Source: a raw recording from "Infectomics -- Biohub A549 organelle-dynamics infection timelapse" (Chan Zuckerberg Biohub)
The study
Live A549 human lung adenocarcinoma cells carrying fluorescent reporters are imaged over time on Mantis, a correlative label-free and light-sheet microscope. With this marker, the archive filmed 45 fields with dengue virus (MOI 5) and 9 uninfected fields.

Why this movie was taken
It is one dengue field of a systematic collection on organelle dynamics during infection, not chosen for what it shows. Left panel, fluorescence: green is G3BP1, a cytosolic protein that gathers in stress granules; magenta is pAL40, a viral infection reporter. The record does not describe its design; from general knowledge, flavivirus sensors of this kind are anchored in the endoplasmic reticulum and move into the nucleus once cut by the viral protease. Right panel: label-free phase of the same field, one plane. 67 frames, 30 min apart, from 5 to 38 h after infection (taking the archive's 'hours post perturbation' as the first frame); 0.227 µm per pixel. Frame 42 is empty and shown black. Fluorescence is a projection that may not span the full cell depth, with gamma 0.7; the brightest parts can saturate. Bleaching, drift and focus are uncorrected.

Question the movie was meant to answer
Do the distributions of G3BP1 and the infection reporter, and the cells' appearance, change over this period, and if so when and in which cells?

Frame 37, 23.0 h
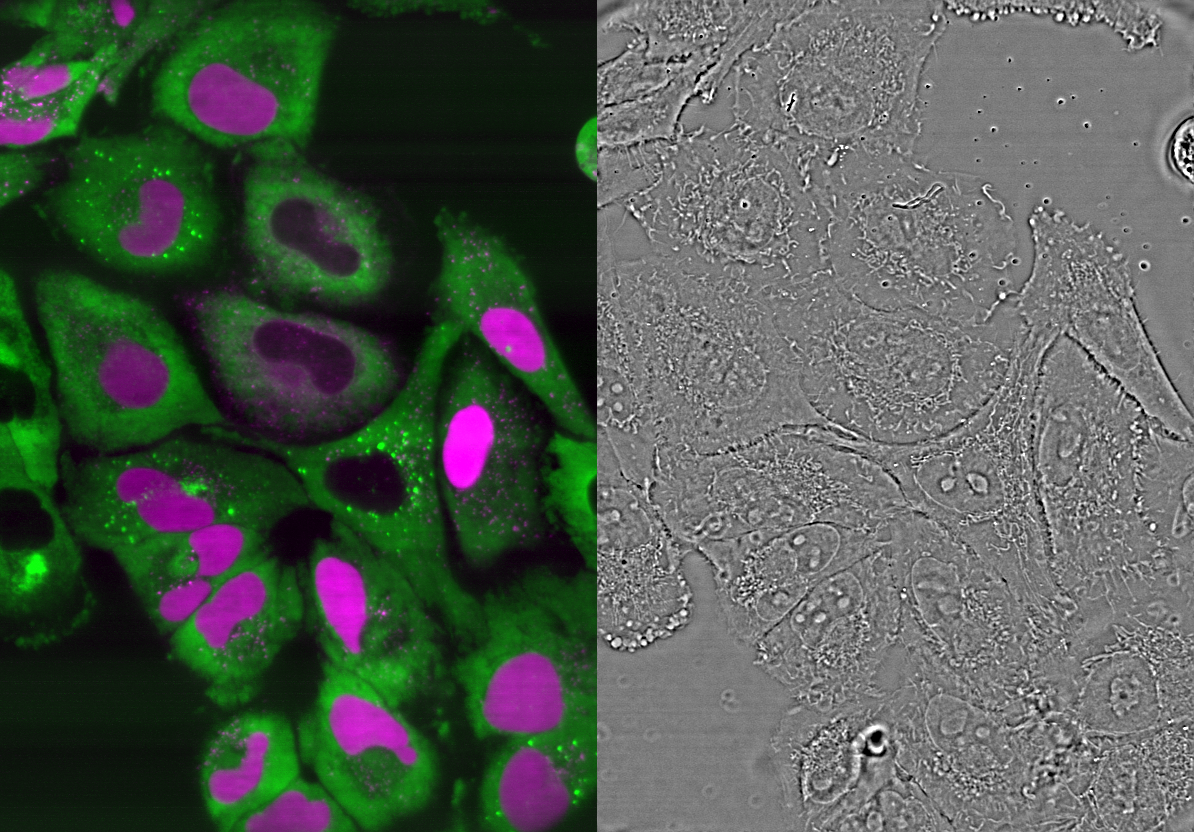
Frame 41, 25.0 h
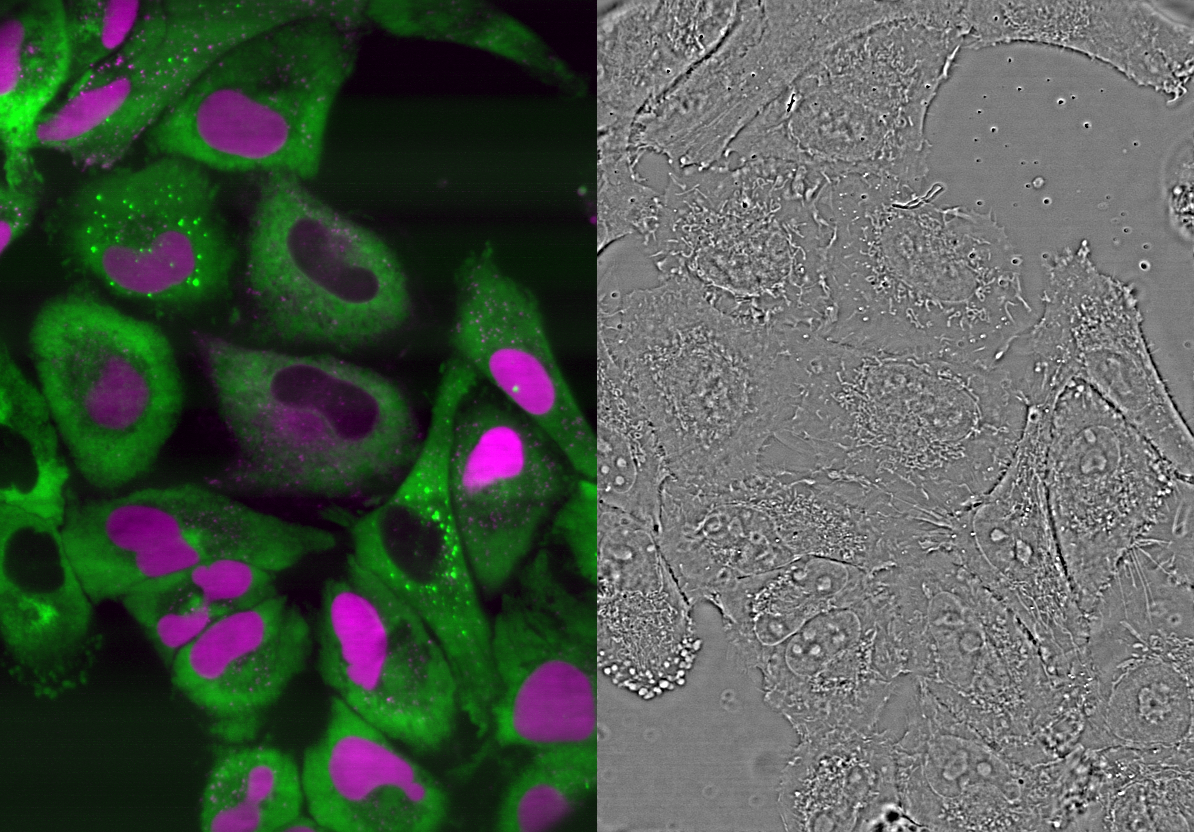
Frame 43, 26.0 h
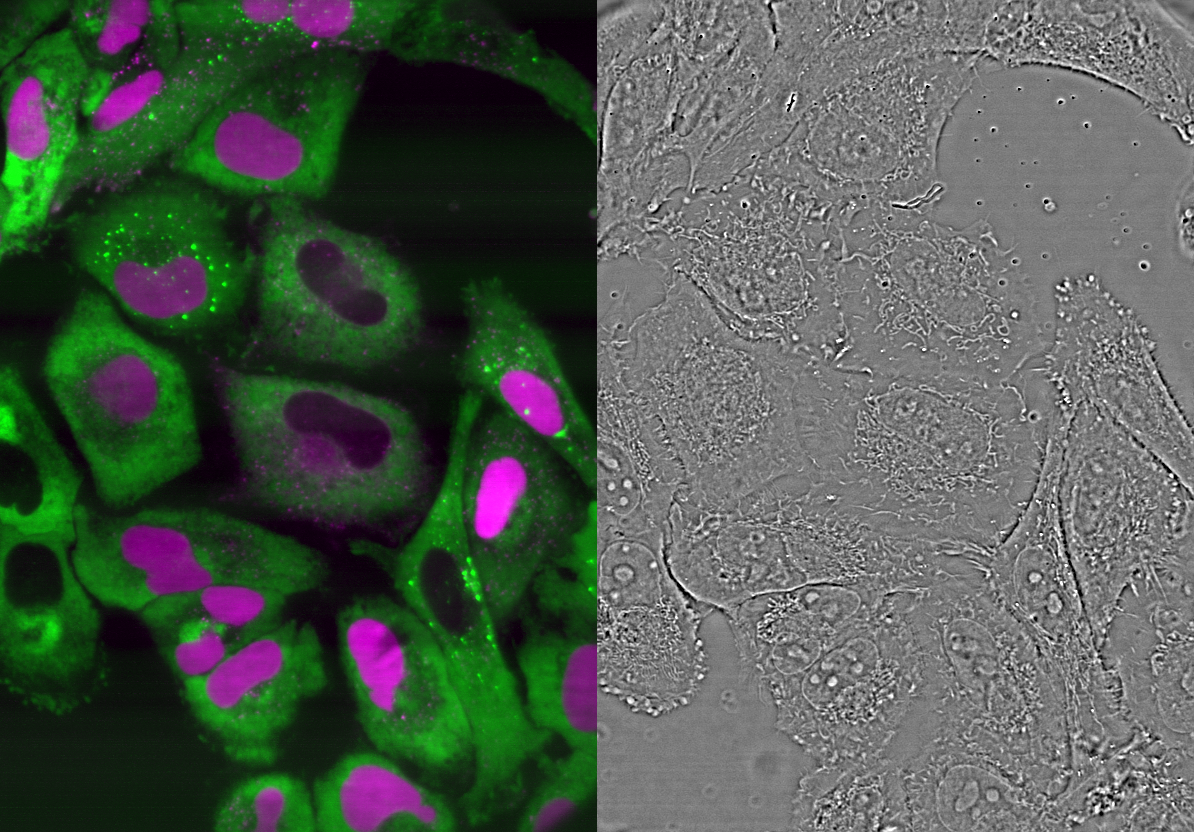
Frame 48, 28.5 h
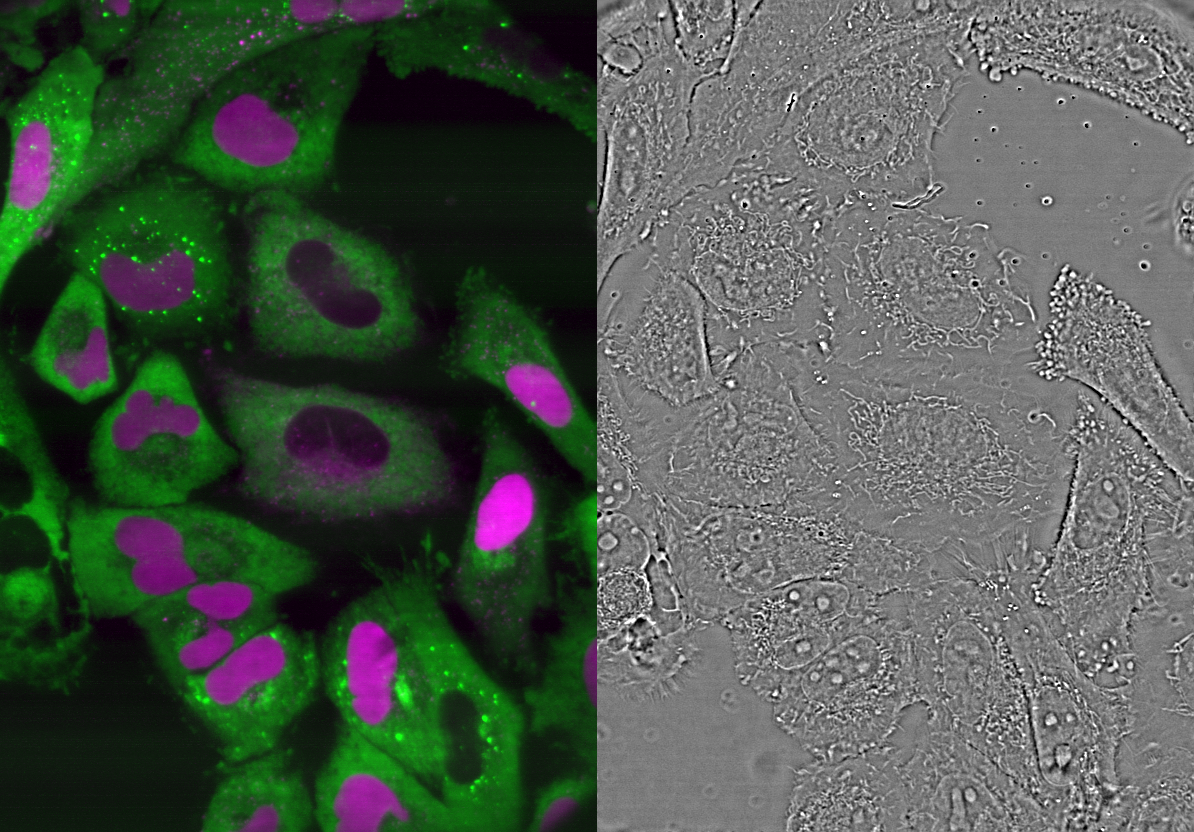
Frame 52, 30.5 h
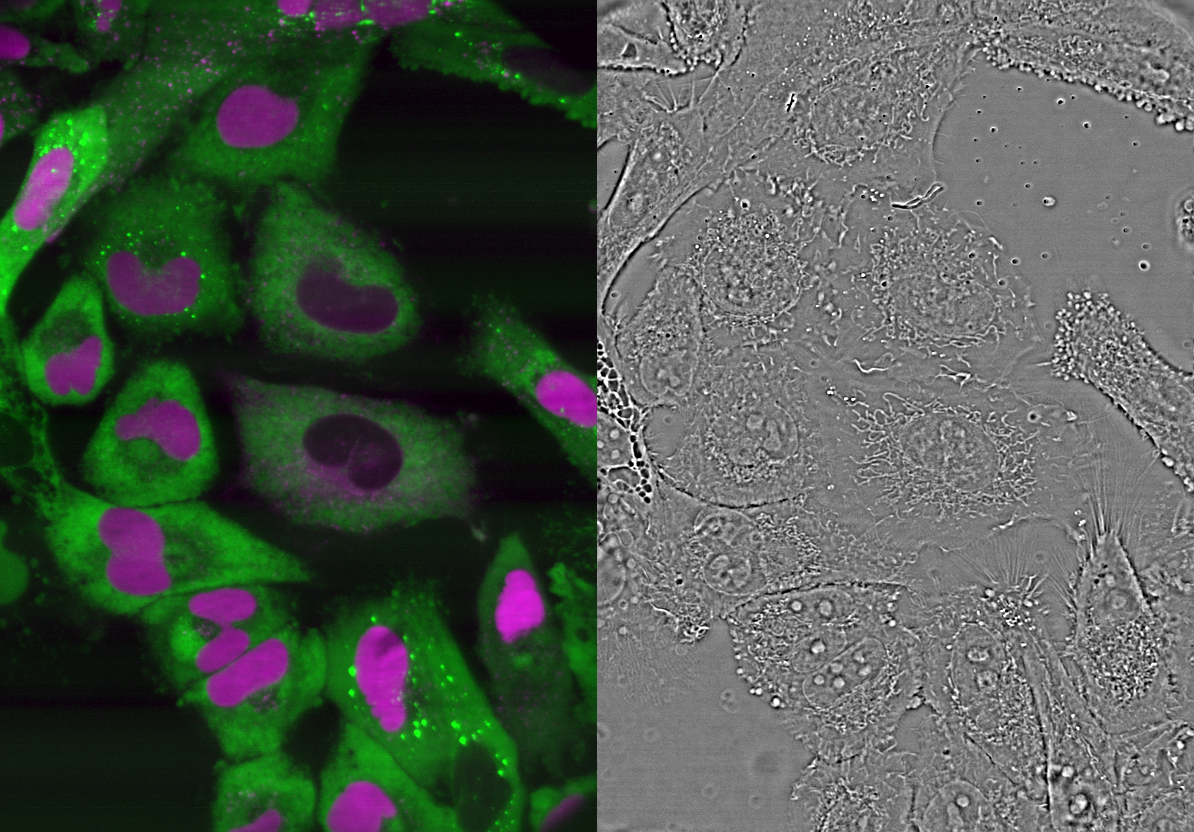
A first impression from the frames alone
G3BP1 condenses in two forms: scattered round granules and an irregular juxtanuclear patch that can last many hours. Seen: besides discrete foci, several cells gather G3BP1 into a coarse patch pressed against or between nuclear lobes. In the former neighbour it is present at 22.5-24.5 h and then vanishes. In the lower-left cell it looks partly ring-like, and in the below-gap daughter it becomes scattered foci by 29.5 h. In the small cell below the gap it sits in the nuclear cleft from about 26 h to the end, thinning around 27.5 h and rebuilding, next to where vacuoles later swell. The notes call these granules. Established: G3BP1 binds dengue RNA and its non-coding subgenomic RNA, and flavivirus replication membranes are perinuclear. Inference: the patch may be a separate state, such as G3BP1 at replication membranes, an aggresome-like deposit or granules gathered by dynein. Thicker cytoplasm in the nuclear pocket is the main alternative, but dispersal into foci weakens it in at least one cell.

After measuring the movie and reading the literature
Stress-granule protein fills a patch beside nuclei
In some dengue-infected lung cells the stress-granule protein G3BP1 gathers, besides forming small dots, in one large and sometimes ring-shaped patch in a dent of the nucleus, which stayed for many hours in several cells, disappeared quickly in a few, and came back in one.

Tests missing first: nothing here marks viral RNA, ER or centrosome, so the patch's identity cannot be tested; cycloheximide, FRAP and the z-stack are not available. A conservation test came out against simple redistribution in the one reversible cell.

The first reader's observation holds. Besides round granules, dengue-infected A549 cells can show one broad G3BP1 patch beside the nucleus, usually in its concave side. Patches occur in 4 of 4 dengue fields and none is convincing in 2 of 2 uninfected fields. All 38 control detector hits were looked at: edges, wedges and thick cytoplasm, with one ambiguous; about half of a random 40 of 310 dengue hits are real patches or rings. The controls share one well and judging was not blinded.

I followed 11 patch cells, chosen by eye. Several keep the patch for many hours: about 16 h in A2, 9 h or more in B3, B2 and B1. In 4 of 11 it disappears quickly while the cell survives, leaving scattered puncta in 3; the fourth coincides with a field shift. It returns in 1 of 11, the small cell below the gap: 4.5-fold at 26.5 h, 1.7-fold at 27 h, 4.0-fold at 29.5 h, with nuclei and phase texture in focus throughout. There, however, total signal around the patch drops 24% without a rise nearby, and climbs again on return. Because the projection may not span the cell, movement out of the imaged depth remains possible for that event; the immediate appearance of puncta speaks against it as the whole story. In the daughter, signal is conserved (124 to 119).

A hollow form is clear in B2, A2 and B1 and faint in B3; in the daughter and A2 it precedes or accompanies the solid patch. Thickness, bleaching and bleed-through do not explain the patches themselves.

The place and shape match the toroidal dengue viroplasm with its bean-like nucleus, and G3BP1 is known in Zika replication complexes. That G3BP1 collects at this compartment is my best inference (0.45). Granules gathered at the centrosome (0.25) and an aggresome (0.12) remain open; the former gains from the patch-to-puncta events, the latter loses from them except for the long-lived A2 and B1 bodies.

So two forms exist, with a ring variant, and they coexist. G3BP1 at a flavivirus factory is expected; what I did not find in print is the live course of the patch in dengue infection. Switching rests on one returning cell and should be treated as a lead. Staining for NS3 or dsRNA, ER and gamma-tubulin, and the raw z-stack of B3 frames 43-54, would decide.

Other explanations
(a) Granules or smaller RNPs gathered at the centrosome (0.25). For: patch replaced by puncta in 3 of 4 losses; coexistence; granular texture in several. Against: smooth, compact or toroidal bodies lasting 9-16 h.
(b) Aggresome-like deposit (0.12). For: juxtanuclear, notched nucleus, long-lived and very bright in A2 and B1. Against: loss within one 30-min frame in three cells (B3 small, B3 daughter, A2 left).
(c) Golgi/pericentriolar reorganisation or sickness not specific to virus (0.1). For: vacuoles or death in several patch cells (B1c dies by f52-55). Against: absent from uninfected fields, though these contain few dying cells.
(d) Thickness, depth or projection (0.05 for the patch itself; higher, about 0.25, for the one loss-and-return). The projection may not span the cell, and the small cell's total is not conserved, so a patch leaving the projected depth is not excluded. Against: new puncta appear at once, phase and nuclei stay in focus, neighbours unchanged.
(e) Bleed-through (<0.03): bright magenta nuclei are dark in green.

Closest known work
Nearest: PMC6613768 (opened, passages): fixed Zika-infected Huh7 cells, G3BP1 in replication complexes and colocalised with envelope protein. Same protein, related virus; no dynamics.
PMC8699624 (opened, passages): Zika and dengue-2 toroidal or spherical viroplasm beside a bean-like nucleus, centrosome-organised. Same place and shape; no G3BP1 in the passages read; dengue at 48 h.
PMC10754076 (opened, passages): live ER imaging of Zika perinuclear main replication compartments, 50-300 um2; dengue too. ER marker, gradual convergence.
PMC4081823 (opened, passages): dengue-2, G3BP1 with viral 3'UTR RNA in cytoplasmic puncta; no large patch in the passages read.
PMC5225315 (opened, passages): no stress granules in dengue-infected Huh7; cites few oscillating ones. Concerns foci, another cell line.
PMC10830107 (opened, passages): G3BP1-dependent condensation of flavivirus RNA; G3BP1 excluded from the SARS-CoV-2 organelle; RNase L bodies, a possible identity for small puncta.
PMC12282152 (abstract only): an arterivirus recruits G3BP1 to replication sites without true granules.
PMC13387004 (abstract only): hepatitis C, G3BP1 recruited late to lipid-droplet rings.
Left as new: a live time course of a G3BP1 juxtanuclear patch in dengue-infected cells, including its ring form, rapid loss (4 of 11) and one return.

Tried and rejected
First detector (a check no output): not specific, used only for a gallery. Strict detector: still about half false in dengue and essentially all false in controls, so counts are supporting only.
Ring search: most best centres fell on nuclei; only B3 f45 and B2 f60 (0.24 centre, 0.51 at 3.5-4.5 um) usable, and B3 f45 is incomplete.
Reporter as volume marker: spoiled by puncta in A2, B1 and the daughter (1.3-2.1 there at f46-49); near background in the small cell.
A check small-cell values at f34-40 come from the adjoining cell. A check tracker failed on A2 left and intermittently elsewhere (A2 right f42, B1a f49, B1d f41-46); these were read from images. A check A2 left discs were off-centre, so its totals are not used; the loss itself is visible in checks.
Nuclear reporter dimming with patch loss in A2 left: seen once, not claimed.
My earlier wording that patch-to-granule change occurs clearly in one cell was too narrow: 3 of 4 losses leave puncta.

